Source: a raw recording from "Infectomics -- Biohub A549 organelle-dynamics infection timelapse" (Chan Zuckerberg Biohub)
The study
Live human A549 lung adenocarcinoma cells carrying fluorescent reporters are imaged in 3D over time on Mantis, a combined label-free and light-sheet microscope, to follow organelles during virus infection. With this marker the collection has 45 Zika fields (MOI 5, five wells) and 9 uninfected control fields (one well).

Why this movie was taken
It is one field of the Zika set (MOI 5), not chosen for what it shows. Left panel: fluorescence, green = SEC61B (endoplasmic reticulum), magenta = pAL17 (viral infection reporter). From general knowledge, not the record, sensors of this kind are anchored in the ER and move into the nucleus once cut by the viral protease. Right panel: label-free phase of the same field, one plane. 57 frames, 30 min apart, 5 to 33 h after infection (taking the archive's hours post perturbation as the first frame); 0.260 µm per pixel. Nine frames are empty in the archive and shown black. Fluorescence is a projection that may not span the whole cell depth, with gamma 0.7 and fixed contrast; the brightest parts can saturate. Bleaching, drift and focus are uncorrected. Fields of one well may overlap.

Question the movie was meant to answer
Do the ER marker, the infection reporter and cell shape change over the hours after Zika virus is added, and if so when and in which cells?

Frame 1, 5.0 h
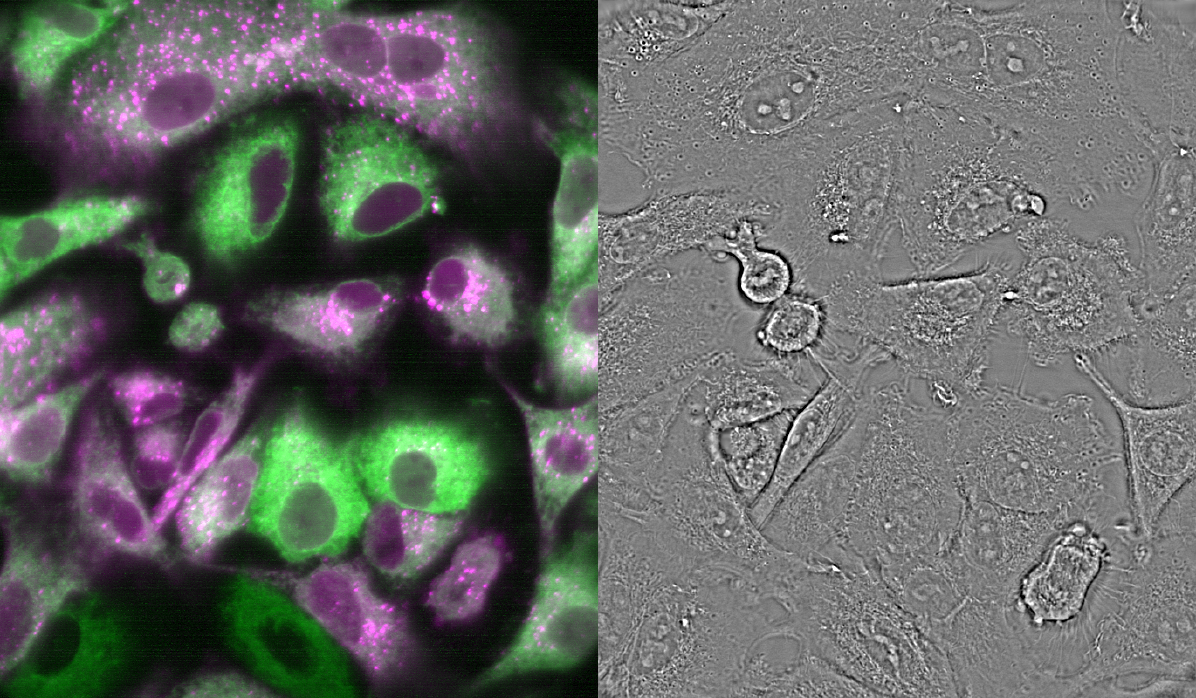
These A549 lung carcinoma cells carry two reporters on the membrane system that Zika virus exploits. SEC61B, part of the ER's protein-import channel, marks the ER and the nuclear envelope continuous with it. Flaviviruses are known to translate their genome at the ER as one polyprotein, cut partly by the viral protease NS2B-NS3, and to remodel ER membrane into replication compartments. If pAL17 works like similar sensors, protease activity should free it from the ER to accumulate in the nucleus.

At 5 h most cells are spread, with SEC61B filling the cytoplasm as a reticular haze and rimming smooth oval nuclei; nucleoli are clear in phase in several. No cell shows an obvious ER clump that would suggest a replication site. Reporter levels differ widely: two cells near the lower edge have almost none, while others carry bright puncta, scattered or clustered beside the nucleus, probably sensor in endolysosomes or Golgi, or aggregates. Many nuclei already hold moderate, diffuse pAL17 signal. This early it may be baseline leakage or light from above and below the nucleus, so infection must be judged by a rise within each cell. A few cells are already rounded, from division, poor attachment or stress; one frame cannot tell.

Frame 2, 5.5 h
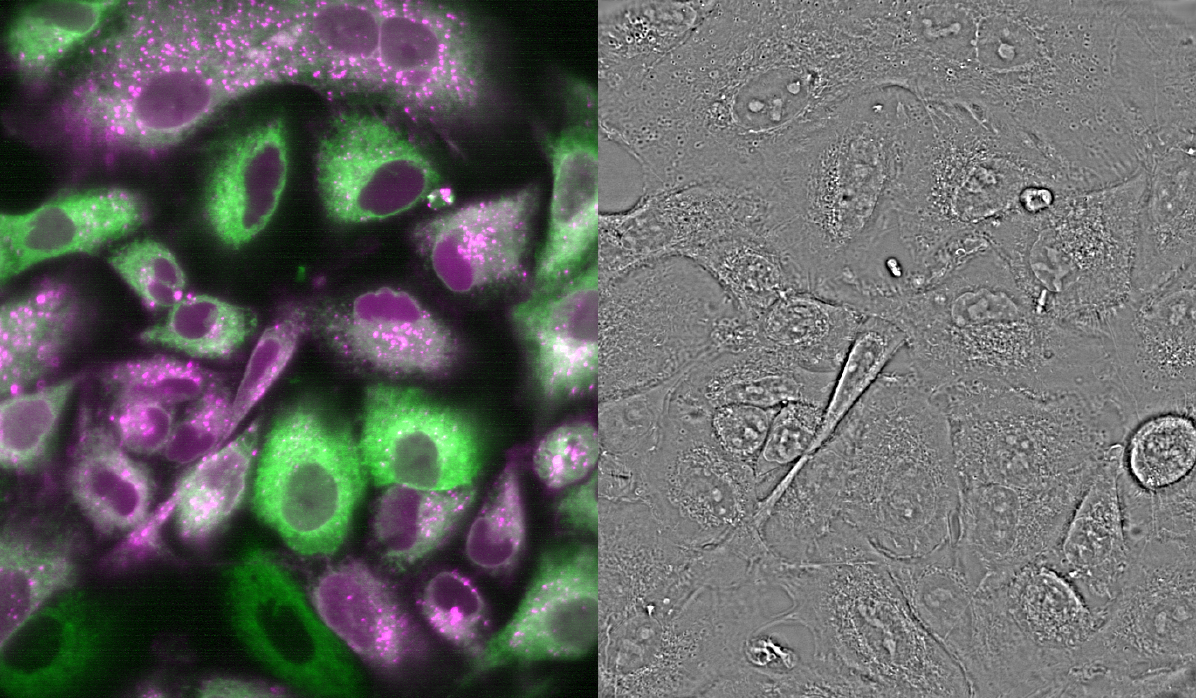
Cell division, rather than infection, drives the clearest changes in this half hour. The two neighbouring round cells, which had no distinct nucleus at 5.0 h, have flattened and now show SEC61B-rimmed nuclei containing pAL17. They are probably daughters rebuilding their nuclear envelopes after mitosis. The round cell with retraction fibres at lower right has given way to two adjacent cells with nuclei, so it probably divided too. The triangular cell at the right edge has instead withdrawn its long process and become a sphere with no clear nucleus, as in mitotic entry. So at least some of the early rounding was division, not virus damage.

The quick return of pAL17 to the new nuclei suggests a soluble, importable pool, which weakens the stray-light explanation but does not show viral cleavage. In two central cells the juxtanuclear puncta have loosened and spread, favouring mobile vesicles over fixed aggregates. SEC61B shows no new ER clumps, and non-dividing cells show no convincing nuclear rise.

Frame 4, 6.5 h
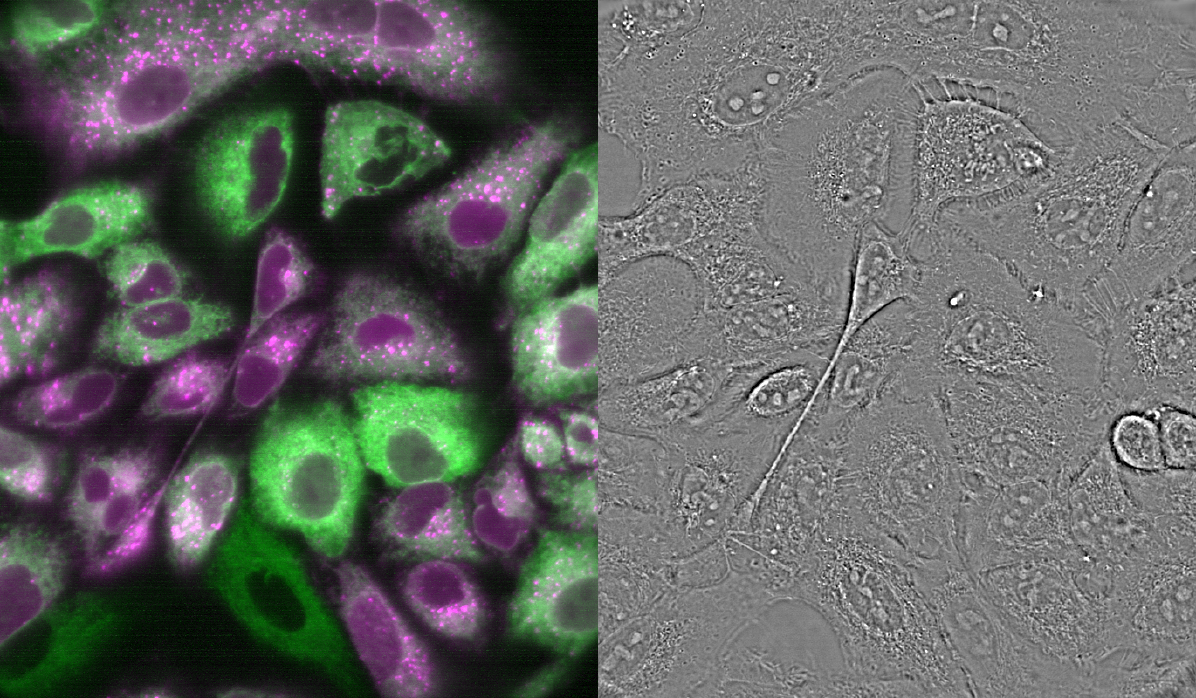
Cell division still dominates. The sphere at the right edge had split into two rounded daughters by 6.0 h, and they remain pressed together at 6.5 h, confirming the suspected mitotic entry. The SEC61B-rich cell in the upper centre is now probably entering mitosis. Its nucleus was smooth and ER-rimmed through 6.0 h. By 6.5 h the rim is ragged, SEC61B membrane crosses the nuclear area and pAL17 has largely left it, while the cell margin pulls in on retraction fibres. Nuclear envelope breakdown explains all of this, including the loss of a soluble nuclear pool into the cytoplasm. Acute damage is possible but less likely; rounding and division would settle it.

The spindle-shaped cell migrates upward, trailing a long, thin tail, and the clustered cells behind it separate and spread. In the cell to the right of the probable mitotic cell, juxtanuclear puncta disperse as it stretches, again suggesting mobile vesicles. No interphase cell shows a convincing nuclear rise in pAL17 or a new SEC61B clump, so infection remains undetected.

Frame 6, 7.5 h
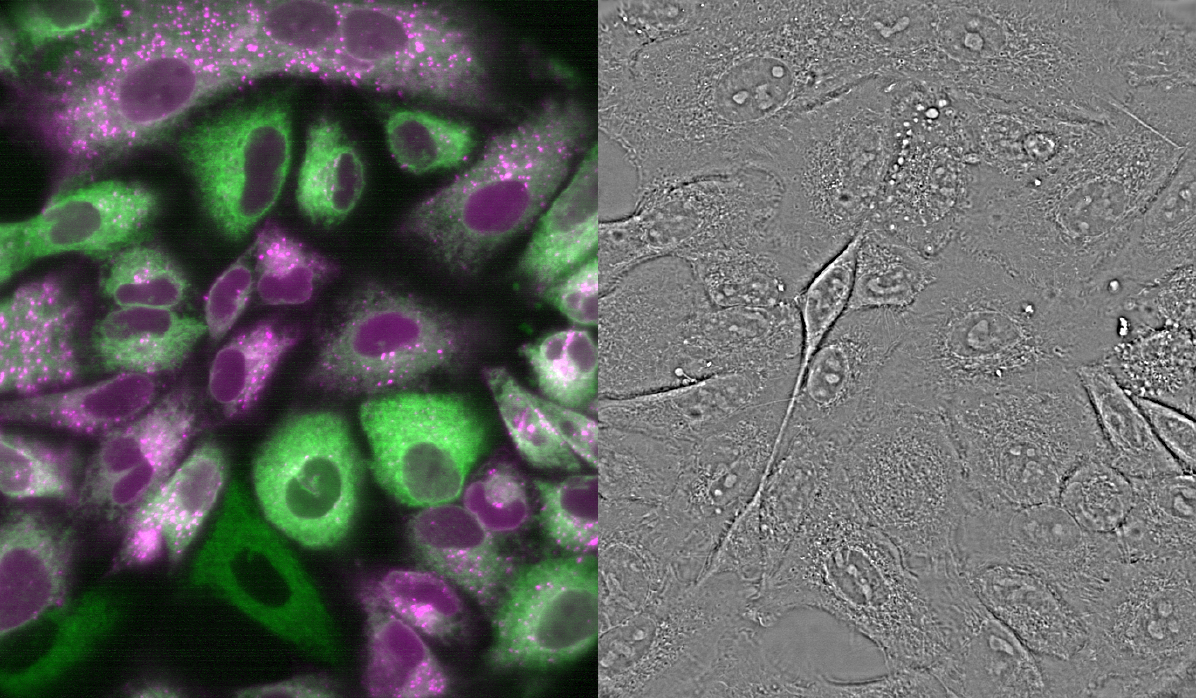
The SEC61B-rich cell completes the suspected mitosis. By 7.0 h it has become two blebbing halves joined by a narrow bridge, and by 7.5 h both daughters are spreading with SEC61B-rimmed nuclei that again hold some pAL17. This rules out acute damage and shows that the nuclear pAL17 loss was reversible, fitting a soluble pool released by envelope breakdown and then reimported.

A second cell at the right edge also rounds at 7.0 h, its ER forming a ring around an excluded central area. At 7.5 h nuclei reappear in what are probably two daughters, the lower with a lobed nucleus and pAL17 puncta gathered in the cleft. The earlier pair beside it elongates and reattaches.

The ER-rich cell in the lower centre newly has SEC61B membrane indenting its nucleus. This could be early mitosis or an envelope fold; pAL17 has not left the nucleus. Interphase cells still show no convincing nuclear pAL17 rise or distinct ER clump.

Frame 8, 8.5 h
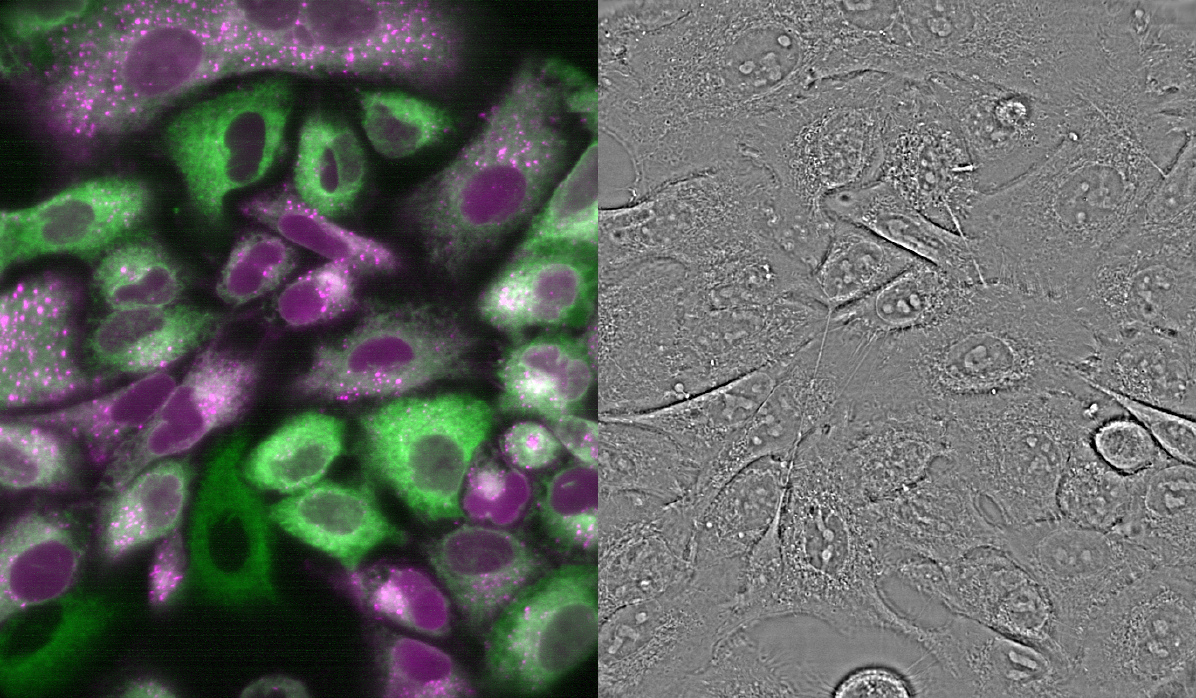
Cell division still dominates, and the ER membrane indenting the lower-central nucleus now reads as early mitosis, not a stable fold. That cell is two blebbing halves by 8.0 h, and by 8.5 h both daughters have flattened, with SEC61B-rimmed nuclei again holding weak pAL17. Such rapid rebuilding shows that ER shaping and nuclear import still work in this lineage.

One daughter of the right-edge pair born by 6.0 h has instead rounded up again, with pAL17 puncta gathered at its centre. So soon after division, loss of adhesion or stress is likelier than another mitosis. The spindle-shaped cell shortens and spreads while its tail thins to a strand; the punctate patch near the strand's end may be its trailing cytoplasm.

In several cells toward the right edge, SEC61B and pAL17 concentrate beside the nucleus, which could be early viral remodelling, organelle clustering or local thickness. Two neighbours there, sisters from the division seen at 5.5 h, also gain nuclear pAL17 in small steps: since 6.5 h by about a half in the upper cell, whose nucleus cups a cluster, and by two-thirds in the lower. Import after mitosis had levelled off in the lower cell by 6.5 h, so early protease cleavage is possible. Most other nuclei have not risen.

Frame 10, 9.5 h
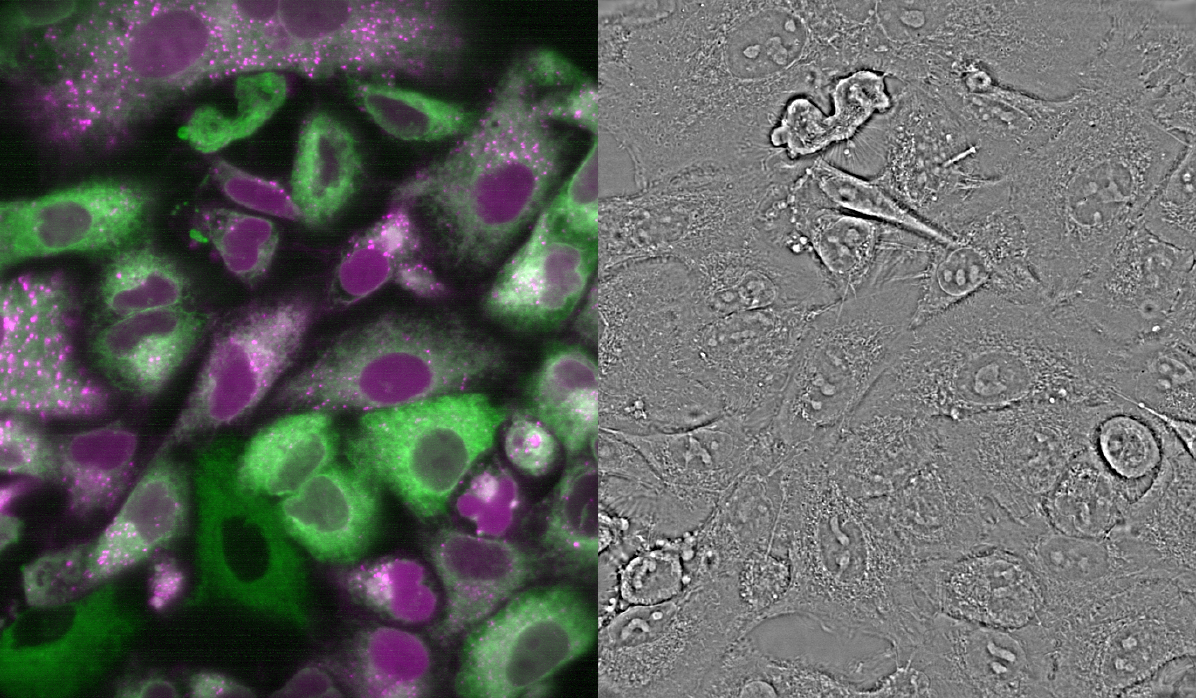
A SEC61B-rich cell is probably dividing while pAL17 starts to shift into nuclei elsewhere. At 8.5 h it was spread, with a smooth, indented nucleus; by 9.5 h it has contracted into a bent, refractile, two-lobed body with no clear nucleus, as in cytokinesis. SEC61B-bright fragments lie beside the small cells below it, probably torn from its retracting edge. Detachment or death stays possible until daughters respread.

The right-edge sphere stays undivided, which further favours stress over mitosis. The migrating cell's long strand has gone in fluorescence, but phase shows a fine strand still rising from the punctate patch, so the patch may remain attached.

Just below the sphere, a nucleus that was already a crescent deepens its clefts around a bright SEC61B- and pAL17-rich cluster. Zika is known to gather ER into a compartment beside the nucleus (PMC13517270), but uninfected cells of this experiment also have nuclei lobed around clusters, so shape alone is weak evidence. Its nuclear pAL17 is more telling: it has risen by about a fifth since 8.5 h, as has its sister's below. In the large, flat upper cell, nuclear pAL17 rises by a similar amount while the cytoplasm dims, which fits the start of protease cleavage.

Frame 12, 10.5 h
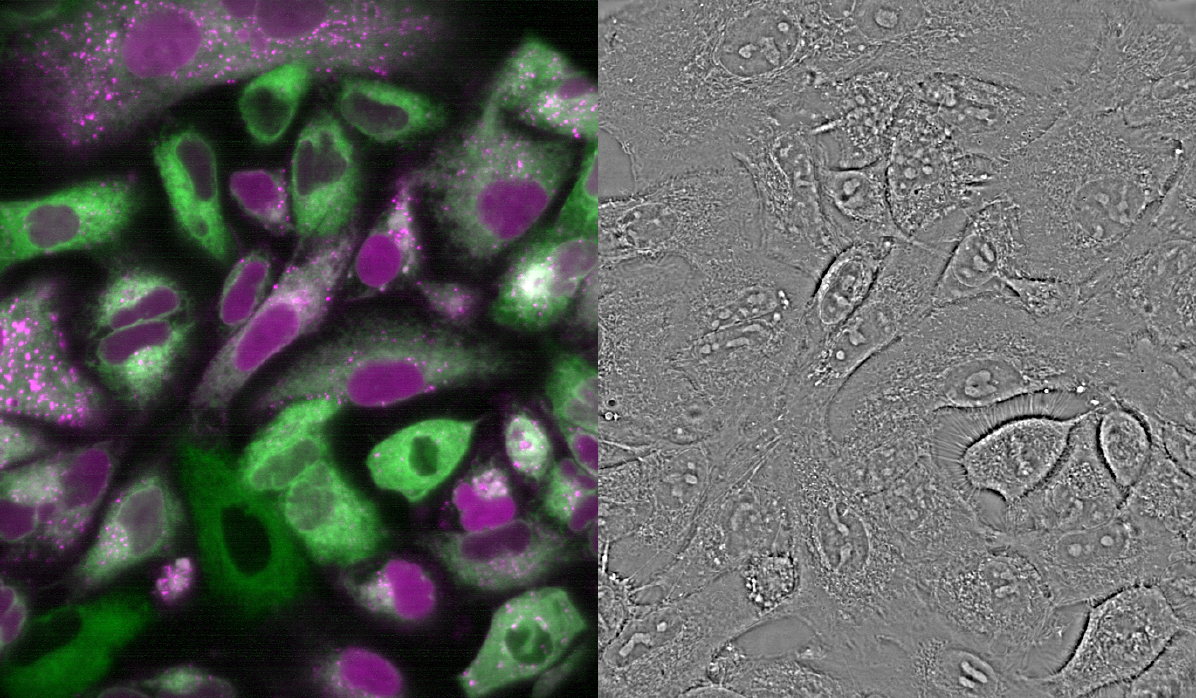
PAL17 is now moving into several nuclei while division continues in others. The two-lobed SEC61B-rich body was in cytokinesis: by 10.0 h it has become two spreading cells with SEC61B-rimmed nuclei.

Two more SEC61B-rich cells are probably entering mitosis. By 10.5 h, the one left of the former sphere has contracted on a fan of retraction fibres around a small, ragged nuclear area, while the lower-right cell has pulled in its edges and SEC61B membrane crosses its nucleus. The sphere itself shows a nucleus at 10.0 h and then elongates, so its rounding was reversible.

In the large, flat upper cell, nuclear pAL17 climbs by another fifth and now exceeds its cytoplasm, which was the brighter compartment at 5.0 h. The lobed-nucleus cell's nucleus is nearly three times brighter than its cytoplasm, although its clefts are shallower. A sensor of this design began translocating about 8 h after dengue infection and stayed put in mock-infected cells (PMC9640912), so protease cleavage is the best reading. A cell near the right edge gathers both markers into a compact juxtanuclear mass yet keeps a pale nucleus, so clustering and cleavage need not coincide.

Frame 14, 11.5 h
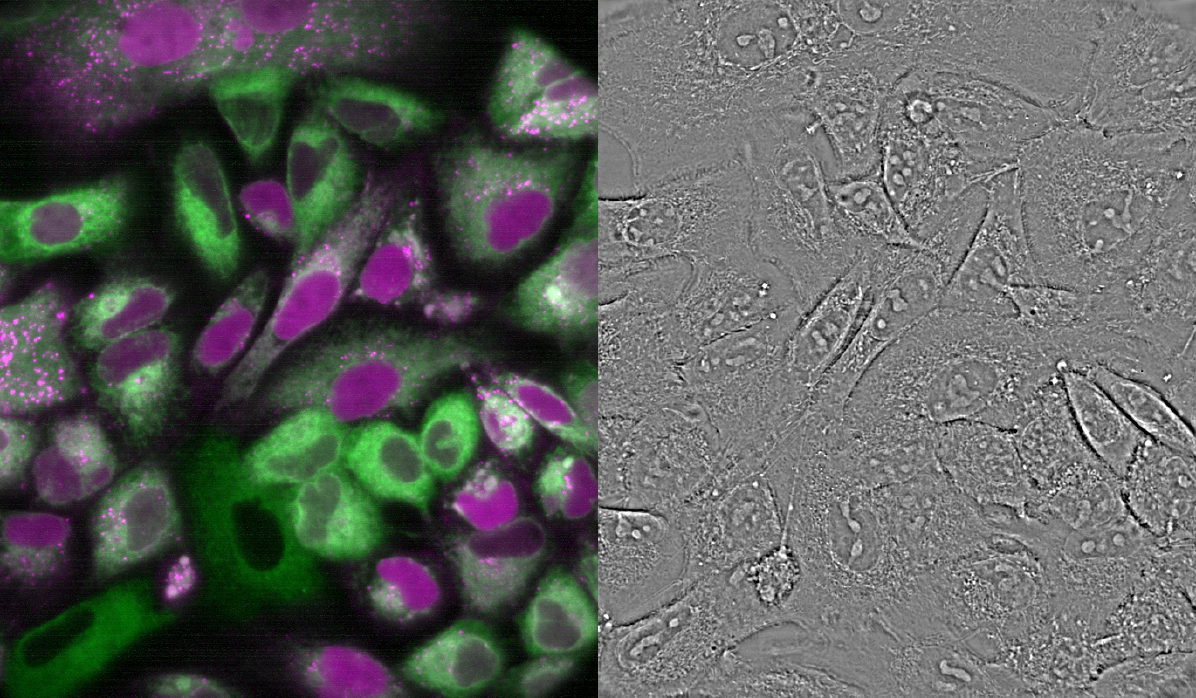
Nuclear pAL17 keeps climbing in a growing set of cells, the first sustained sign of infection, while the last suspected mitoses finish. In the large, flat upper cell, the nuclei are now about 1.6 times brighter than the cytoplasm, having been dimmer than it until about 9 h. The central and upper-right spread cells, the central spindle-shaped cell and the SEC61B-rich cell at the left edge follow. Nuclei brighten as cytoplasm dims, so neither bleaching nor thickness explains it; viral cleavage fits best.

The SEC61B-rich cell on retraction fibres has become two cells by 11.0 h, with small, irregular nuclear areas. By 11.5 h the daughters have larger, ER-rimmed nuclei holding weak pAL17, as expected from envelope reassembly and resumed import. An ER fold still cuts into the right daughter's nucleus. The lower-right cell also divides by 11.0 h, and its daughters flatten.

ER clustering follows its own course. The compact juxtanuclear mass near the right edge shrinks as its cell spreads, favouring transient clustering. In the lobed-nucleus cell, whose nucleus is still brightening, the cluster persists as rounded globules that could be replication compartments, swollen endolysosomes or ER whorls. A right-edge neighbour gathers a smaller cluster.

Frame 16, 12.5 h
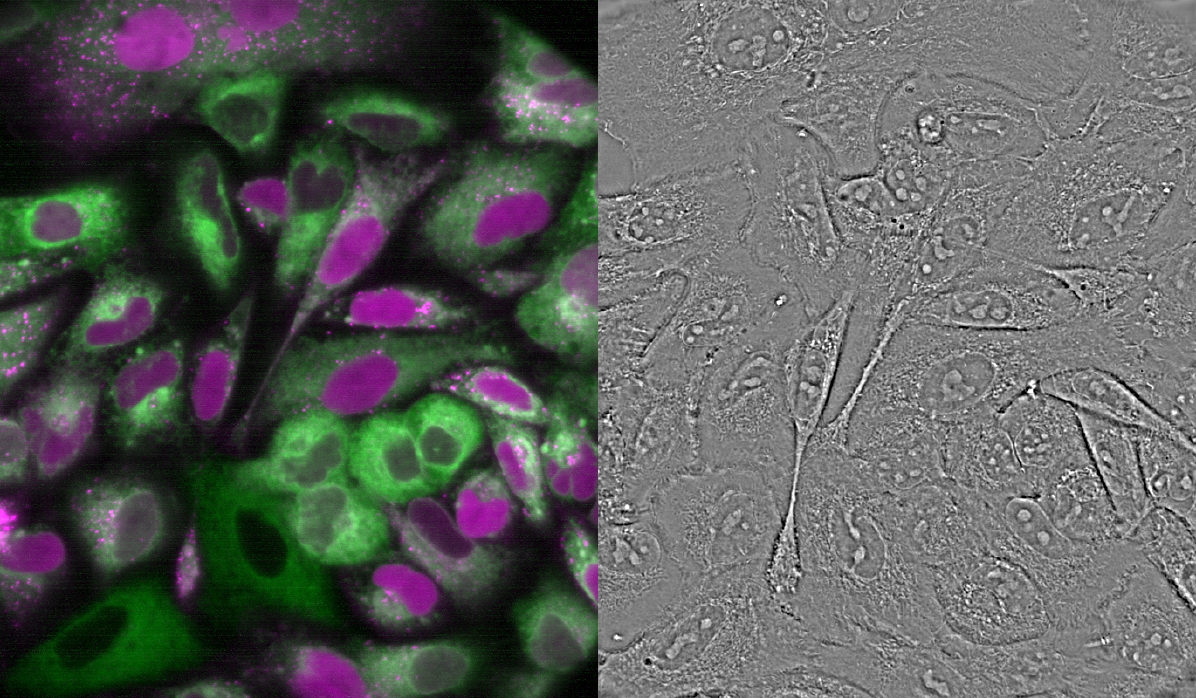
PAL17 now marks infection in most of the cells with clear nuclei: the large, flat upper cell's nuclei reach about 2.4 times its cytoplasm, and the SEC61B-rich cell at the left edge has doubled its ratio since 8.5 h. The daughters of recent divisions in the lower centre stay near 1, the level seen in uninfected fields. The lobed-nucleus cell keeps its high nuclear signal while its globules shrink and its nucleus opens from a deep cup to a shallow notch, so nuclear shape and ER clustering fluctuate although cleavage has gone far.

Migration continues. The punctate patch at lower left is trailing cytoplasm still tethered to the narrow cell above: phase shows the connecting strand thickening by 12.0 h as that cell shifts down toward it, and the patch lengthens as if under tension. The central spindle-shaped cell moves the opposite way, drawing its rear into a thin tail, while its neighbour swings across and elongates.

In the recently divided right daughter, the ER fold across the nucleus shrinks to a small spot, fitting continued smoothing of the rebuilt envelope. The right-edge neighbour keeps a bright cluster beside a multilobed nucleus, so replication compartments remain possible there.

